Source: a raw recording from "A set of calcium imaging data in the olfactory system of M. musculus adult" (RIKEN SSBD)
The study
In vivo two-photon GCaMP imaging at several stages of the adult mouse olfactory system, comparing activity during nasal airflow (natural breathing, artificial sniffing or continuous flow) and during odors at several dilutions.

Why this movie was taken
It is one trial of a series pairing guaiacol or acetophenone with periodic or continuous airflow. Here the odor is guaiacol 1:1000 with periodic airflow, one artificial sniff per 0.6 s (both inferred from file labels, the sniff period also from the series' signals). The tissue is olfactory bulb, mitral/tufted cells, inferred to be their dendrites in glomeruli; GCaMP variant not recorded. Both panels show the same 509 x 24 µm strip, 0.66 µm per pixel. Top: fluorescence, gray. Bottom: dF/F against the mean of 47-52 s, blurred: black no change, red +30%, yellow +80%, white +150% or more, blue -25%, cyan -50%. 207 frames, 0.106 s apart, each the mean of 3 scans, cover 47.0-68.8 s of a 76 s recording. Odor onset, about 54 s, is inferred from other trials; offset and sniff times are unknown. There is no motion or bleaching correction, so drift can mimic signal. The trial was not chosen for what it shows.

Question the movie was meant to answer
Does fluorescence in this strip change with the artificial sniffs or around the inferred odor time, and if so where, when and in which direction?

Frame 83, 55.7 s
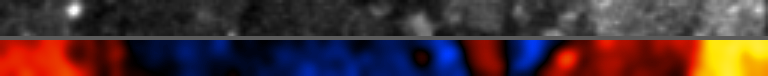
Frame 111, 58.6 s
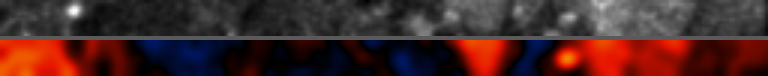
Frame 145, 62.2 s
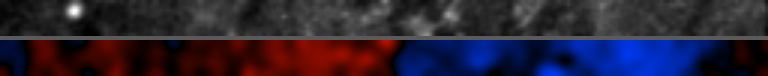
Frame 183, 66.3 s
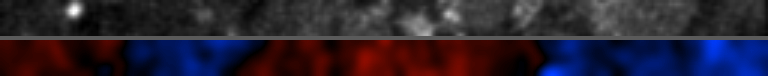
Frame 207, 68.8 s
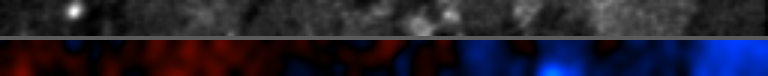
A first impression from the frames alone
Post-odor rise in two separated regions, with a possible shared late peak near 62.6-63.2 s. Frames: the central neuropil steps up at 60.6-60.9 s, but in the sampled frames looks highest at 62.6-63.2 s. The neuropil on both sides of the compact body, which the notes call near baseline, also becomes clearly positive by 61.9-62.2 s and is strongest at about the same 62.6-63.2 s. The dim neuropil between stays low in those frames, and the outermost edge does not join. Inference: the off response may have two parts, a fast step at the end of odor and a slower build-up shared by glomeruli roughly 100 µm or more apart, for example rebound plus slow disinhibition or neuromodulation. Sampling near one sniff phase could exaggerate the later peak.

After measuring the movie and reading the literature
Late shared peak after odor is sniff sampling
After the odor ends, one patch of the mouse olfactory bulb brightens within a second or two and then fades, while a second patch dips and partly brightens again about two seconds later, so the late peak the two seemed to share came largely from looking at single moments of the sniff cycle.

Does a slow excitation, shared by separate glomeruli, build up after an odor ends? Not in the three guaiacol trials examined. The appearance came largely from single frames of a signal that ripples with every artificial sniff. What cannot be tested here comes first: no odor trace, airflow trace, drug or varied odor duration exists, so every cause below is inference.

The central neuropil is near baseline late in the odor and brightens soon after it ends. Averaged over whole sniffs, the main trial peaks at 61.07 s and falls to +0.05 by the end. A late rise appears in none of 24 window choices in any of three trials. A fall between early and late windows is clear in the repeat, moderate in the main trial and absent with continuous airflow, where the peak comes at 61.92 s, so the rise is not always a single fast step. The reader's sampled frames met sniff troughs at 61.3 and 61.9 s and crests at 62.6 and 63.2 s, which made the later moments look highest. This is an ordinary off response of a reported kind.

The two sides of the bright body differ. The right side is raised during odor and stays raised, with no late step in any of three trials. The left patch, roughly 20 µm wide and strongly odor-excited, falls to +0.03 and climbs to about +0.10 over two seconds. It does so in two of two periodic trials, beyond the pre-odor null in 24 and 22 of 24 windows, and in the gray panel too. Continuous airflow is undecided: 10 of 24 windows.

Could processing or movement have made this? Averaging three scans and blurring cannot create a two-second rise, though the blur mixes neighbours. The body's measured centre moves left by 0.3-0.6 px with the hump. Its right flank does not darken in the trials with the hump, so brightening beside it is the likelier reason. Axial movement is untested.

The simplest account is a short post-odor depression cutting into a fading positive signal, since regions that dip elsewhere recover over the same seconds. Residual odor could supply the tail: the right-edge glomerulus stays sniff-locked until about 64 s in both periodic trials and not in the continuous one. Against this, sniff modulation in the left patch itself does not grow.

In two of two periodic acetophenone trials the central region returns from about zero to +0.37-0.40; in the one continuous trial it stays near -0.25. Slow washout is not excluded.

The nearest paper opened is PMC13066794. The source paper was not found.

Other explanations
Shared slow disinhibition or neuromodulation: central has no late rise in 0 of 24 windows in any of 3 trials while left rises in 2 of 2 periodic trials; edge and dim neuropil do not join. A slow shared drive masked by central decay is not strictly excluded. About 0.08.

Spontaneous fluctuation in the left patch: a small pre-odor bump is visible near 53.4 s in main, and in 101 late fluctuations reach 0.045, above the rise itself. Against: same direction and latency in 2 of 2 periodic trials, above null in both. About 0.15.

Sniff-driven re-excitation during washout: in 2 of 2 periodic acetophenone trials the central region goes from about zero to +0.37-0.40 by 3.5-5 s after odor end, and in the 1 continuous trial stays at -0.20 to -0.26. A different odor and region, so only an analogy for the left hump. About 0.25.

Movement of the bright body: its measured centre moves left by 0.56, 0.44 and 0.31 px between the two windows in main, 103 and 101, ordered like the hump, so this needs stating. The brightening patch would itself pull the centre left. A moving body should darken its right flank; px 80-90 changes by +0.006, +0.003 and -0.019, no matching loss in the two trials with the hump. Axial shift and blood signals are untested. About 0.08.

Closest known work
Nearest: PMC13066794 (opened, passages read), mitral/tufted glomerular dendrites in Thy1-GCaMP6f mice. Same: different glomeruli active during and after odor, suppression of some and rebound of others after offset, lasting seconds. Differs: 5 s odors, hundreds of glomeruli; the passages read show no artificial-sniff versus continuous-flow comparison and no dip followed by re-excitation in an odor-excited glomerulus. That dip and return is all that is left as new here.

PMC4219419 (opened, passages): mitral cells occasionally show off responses, interneurons rarely, and none in almost 1000 external tufted cell-odor pairs.

PMC3578271 (opened, passages): off responses in juxtaglomerular neurons, latency following odor duration; cells rather than neuropil.

PMC3610170 (opened, passages): in awake mice, sniff bursts after odor can produce apparent off responses; here sniffs are inferred to be artificial.

PMC8059884 (opened, passages): some glutamate signals onto mitral/tufted dendrites return slowly to baseline after odor.

PMC6597857 (opened, passages): inhalation-linked suppression; no post-odor hump seen in the passages.

PMC4585128 and PMC11908152 (opened): no match for the offset words.

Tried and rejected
Late central peak: rejected by cycle averaging, 0 of 24 windows in each of 3 trials. A common late step on both sides of the body: rejected, the right side shows none in 0 of 3 trials. Colour decoding as the cause: rejected, the gray panel gives the same left rise in both periodic trials. In-plane drift of the whole strip (at most about 0.1 px in main and 0.2 px in the other guaiacol trials), saturation (about 0.03-0.04% of pixels) and repeated frames: rejected. Larger sniff modulation during the left hump: looked for and not found. Alignment to odor end does not change the result. The left region was chosen from the main trial, so only 103 is an independent test; null windows overlap and are not independent samples.

